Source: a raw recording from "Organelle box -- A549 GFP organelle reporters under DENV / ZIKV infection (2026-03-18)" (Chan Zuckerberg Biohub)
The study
Live A549 human lung adenocarcinoma cells, each well carrying one GFP-tagged organelle marker, were imaged in 3D every 6 h on a spinning-disk confocal, in two uninfected wells, one Dengue-virus well and one Zika-virus well per marker. The collection allows organelles and cell shape to be compared with and without infection.

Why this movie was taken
It is one of 18 uninfected control fields for MAP4, here from well B1; nobody chose it for what it shows. Left: GFP-tagged MAP4, a marker for microtubules, as a maximum projection that may not span the cells' whole depth, shown with gamma 0.7 and fixed contrast; the brightest parts can saturate. Right: label-free phase, one plane, reconstructed from brightfield. Scale 0.353 µm per pixel. There are only 4 frames, at 0, 6, 12 and 18 h after the first, so cells can move, divide or detach unseen between them. No virus was added to this well. No correction for bleaching, drift or focus was added, and fields of one well may overlap.

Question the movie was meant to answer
Without virus, how do the MAP4 signal and the number, shape and arrangement of the cells compare across the four time points?

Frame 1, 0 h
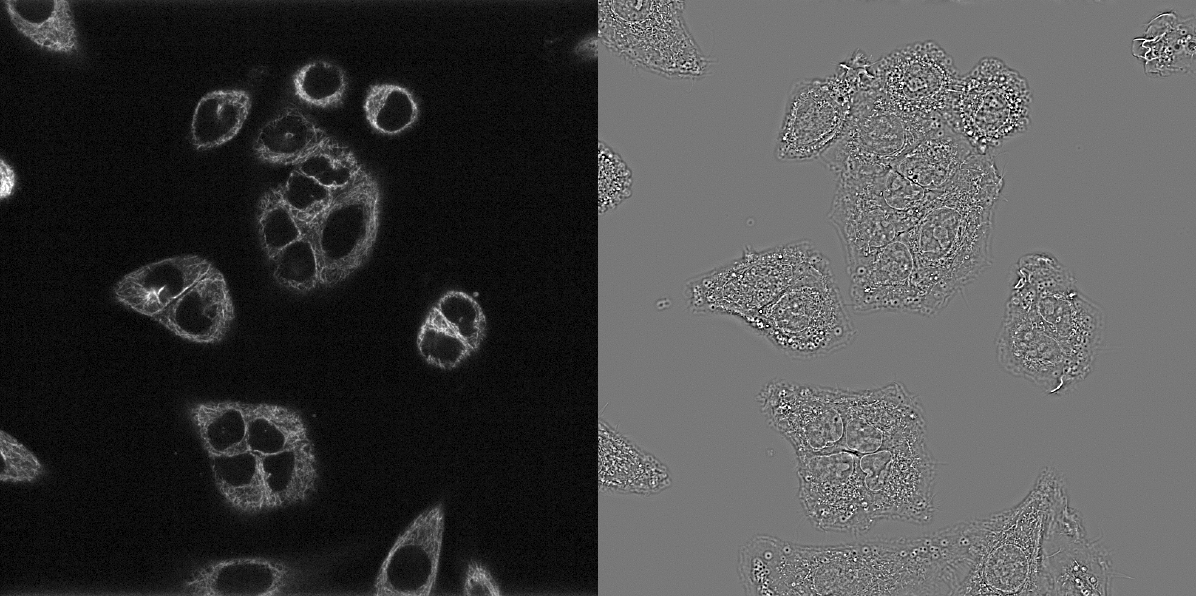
A549 cells are epithelial tumour cells that crawl, divide and stick to their neighbours, so sparse cultures grow as islands. Their microtubules give each cell its shape, carry organelles and rebuild into a spindle at mitosis. MAP4 binds along the microtubule wall and is known to stabilise it, so the GFP tag reports the polymer network. With no virus in this well, the series tests how far growth, movement and division alone reshape cells and network over 18 h.

At this point nearly all the cells look to be in interphase: fine MAP4 filaments form a mesh around dark nuclei that exclude the protein, and no spindle is evident. The cells sit in an island of about nine, a tight foursome, two pairs and several cells cut by the field edge. The pairs and foursome are probably sisters from recent divisions, though cells could also have met by crawling. Filaments run densely along cell–cell borders, and one cell of the left pair has a bright focus, perhaps a centrosomal array or bundle. Phase shows cell margins spreading well beyond the MAP4 mesh, probably because the projection misses the thin, flat edges near the substrate, so the network's outline understates cell area.

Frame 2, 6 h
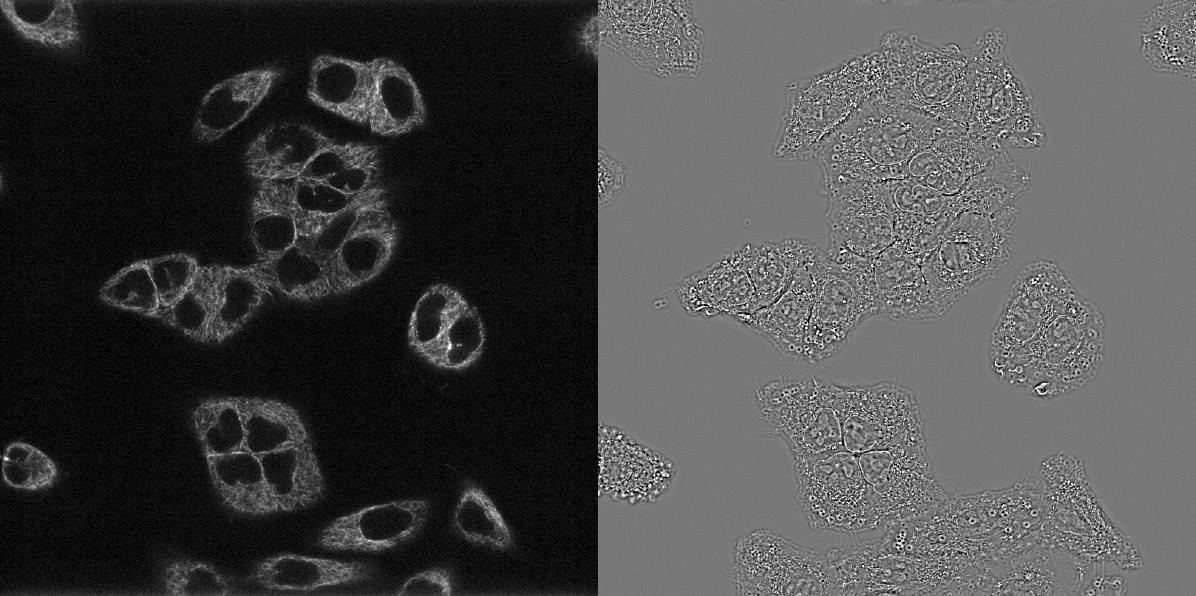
The pair left of the island has become a group of four smaller cells, so both its cells probably divided, unseen, within these 6 h. Matched timing fits sisters sharing a cell-cycle phase, and the bright MAP4 focus at 0 h may have been a centrosomal array preparing for mitosis. The daughters already have interphase meshes, meaning any spindles have been dismantled and rebuilt as spread networks, and the group now touches the island.

In the island, the very large nucleus (about 210 µm² in outline at 0 h) has given way to a round nucleus and an elongated dark zone of roughly 120 µm² each, as expected if that cell also divided, though overlap could mislead. The two rounded cells at the island's top have broadened and meet in the MAP4 view, probably by spreading along a contact phase already suggested. The foursome stays four and the right-hand pair stays two, so division is patchy. The foursome's lower margin now meets the elongated cells below it, which narrows the free space by spreading or crawling without any division in the foursome. Along the bottom edge, extra cells could be newborn or arrivals.

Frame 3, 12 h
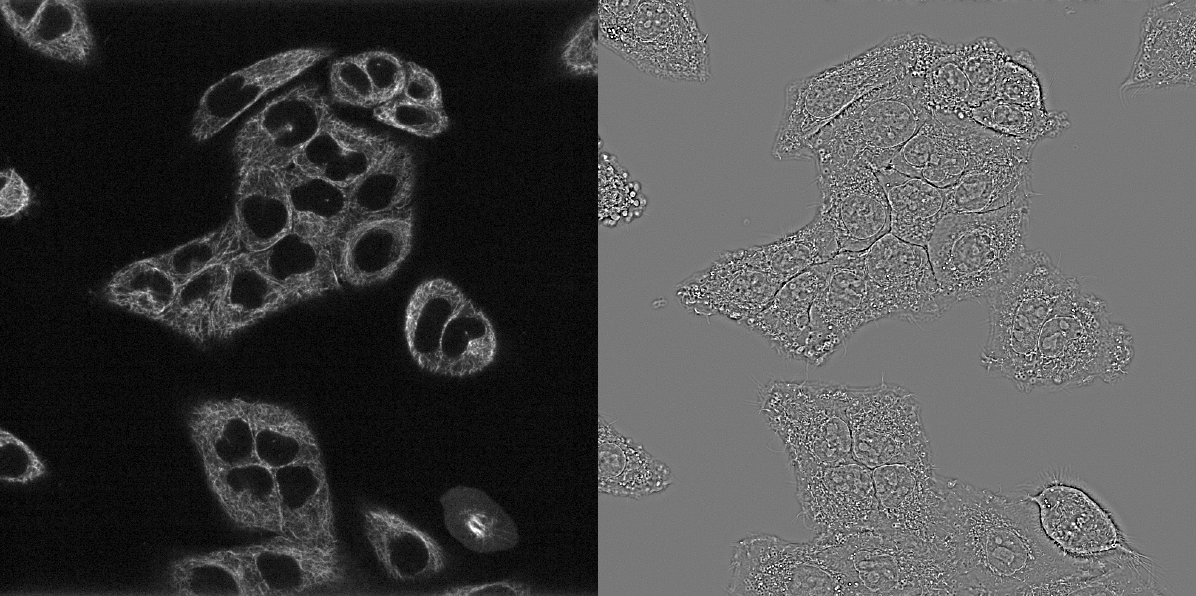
The culture is still proliferating, and one cell is now caught in mitosis. The spindle-shaped cell at the lower right has swapped its interphase mesh for a compact bright spindle in diffuse MAP4 signal. Its array has disassembled, probably releasing MAP4, whose phosphorylation in mitosis is known to lower its affinity for microtubules [PMC12830715]. In phase its rounded body trails retraction fibres that keep it anchored. The spindle is mainly two bright bars, about 8 µm long, lying side by side along the cell's long axis. They are probably fibre bundles running pole to pole, since a spindle often follows that axis, but they could be two half-spindles flanking the chromosomes. Phase shows no clearly separated chromatin sets, so metaphase is likely and the exact stage stays open.

The pair at the island's top is now four cells, so both probably divided unseen. The outer two are smaller and more compact and may have divided later. The left group has merged with the island, joined along filament-lined borders, and the right-hand pair's thin margin now touches the island in phase although its MAP4 mesh still looks separate. Beside the large-nucleus cell, the former dark zone is now a distinct neighbour's nucleus, supporting two cells but not showing a division. The foursome and right-hand pair have still not divided, though the right-hand pair's nuclei have enlarged from about 105 µm² at 6 h to 130–155 µm², as growing cells' nuclei do before mitosis. Cycling remains unsynchronised across the field.

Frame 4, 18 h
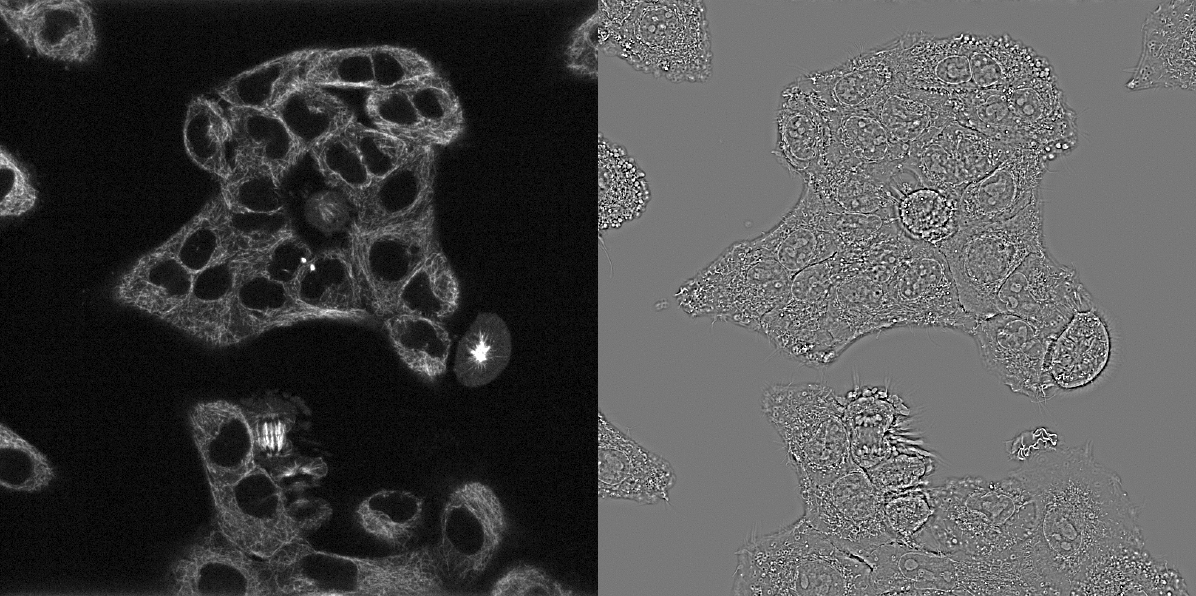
A burst of division now reaches most cells that had not yet divided. In the island, five cells that each had one large nucleus at 12 h (about 165–200 µm²) are each replaced by two neighbouring cells, mostly with smaller nuclei, so all five probably divided unseen. A sixth is still in mitosis, a rounded cell inside the island whose spindle is dim, perhaps because the projection misses part of it. The cells born earlier, in the left group and the top four, remain in meshed interphase.

The two lagging groups have joined in. Two cells of the foursome keep interphase meshes, while a third holds parallel MAP4 bars between chromatin bands about 11 µm apart in phase. That is an anaphase central spindle, with bundled microtubules between the chromosome sets. The small compact bodies below are probably the fourth cell's daughters. Where the right-hand pair lay there are now three cells joined to the island: two meshed cells with small nuclei, probably daughters of one, and a rounded cell, probably its former partner. Its radial MAP4 star is either prometaphase with poles close together or a spindle seen end-on.

Two bright MAP4 spots, about 4 µm apart, sit between two nuclei where 12 h showed one, which favours the two sides of a midbody over paired centrosomes. The 12 h spindle is gone and meshed cells occupy its area, but there are no more cells there than before, so its daughters cannot be identified and one may have left the field.

The upper cells' meshes now abut the island's, filling gaps seen in MAP4, and filaments bundle along its concave free edge. Without virus, networks are dismantled in dividing cells while neighbours stay meshed.

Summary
A549 cells grow as adherent islands while each one rebuilds its microtubules around division. In interphase a MAP4-coated mesh surrounds the nucleus and runs along cell borders. In mitosis the mesh is replaced by a spindle within diffuse MAP4, then daughters regrow it. At 0 h nearly all cells were meshed, in a loose island, a foursome, two pairs and edge cells. By 6 h the left pair had become four cells touching the island, a large-nucleus island cell had probably divided, and the foursome met the cells below it. By 12 h the island's top pair had become four, the left group had merged, the right-hand pair touched the island, and one lower-right cell held a spindle while retraction fibres kept it anchored. Between 12 and 18 h five more island cells probably divided. At 18 h one foursome cell was in anaphase beside probable new daughters, and two other rounded cells were in mitosis, one inside the island and one with the former right-hand pair, now three cells joined to it. Division, spreading and probably crawling together closed the gaps. The divisions between frames are inferred from cell number, nuclear size and position.

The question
The movie answers it partly. By rough count, cells rise from about two dozen at 0 h to nearly forty at 18 h. Edge crossings blur that total, but the groups that stay in view go from 17 cells to about 20, 22 and 29, with three of the last in mitosis, so division explains most of the rise. The area covered in phase grows less, from about 40 to 55% of the field, so cells pack more closely. The upper cells already touched the island in phase at 0 h; the left group joined by 6 h and the right-hand pair from 12 h, while the foursome joined the lower cells but stays apart from the island. Interphase MAP4 remains a filamentous mesh in all four frames, with almost unchanged typical brightness; the meshed area roughly doubles as cells multiply and spread. The strong changes are mitotic, at 12 and 18 h. Saturation, partial-depth projection and uncorrected bleaching and focus prevent firm intensity comparisons. One field cannot describe variation between wells or show what infection would change.

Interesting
1. Division passes through the island roughly once per cell. Of the 17 cells in the interior groups at 0 h, about 12 divided by 18 h, three are in mitosis and two are still meshed, and no daughter visibly divided again. Neighbours often divide close together: the left pair by 6 h, the top pair by 12 h, two foursome cells and the right-hand pair around 18 h. Similar cycle lengths in sisters are known from many cell types [PMC7018508], but sisterhood here is a guess. Moderate confidence; lineage tracking every 10 min with a FUCCI cell-cycle reporter would test it.

2. Several interphase nuclei are notched, and at 12 h MAP4 foci sit in or near notches in an upper-island cell and a right-hand-pair cell. Centrosomal microtubules or their motors may dent the nucleus. Low to moderate confidence, because a projection can misplace foci; imaging pericentrin and lamin in 3D, then washing nocodazole in and out, would test it.

3. At 18 h MAP4 filaments align along the island's concave free edge. Microtubules may follow a contractile actin cable, or cells may simply be stretched there. The alignment is clear but its cause is a guess; imaging F-actin and myosin, then cutting the edge with a laser or inhibiting myosin, would separate these.

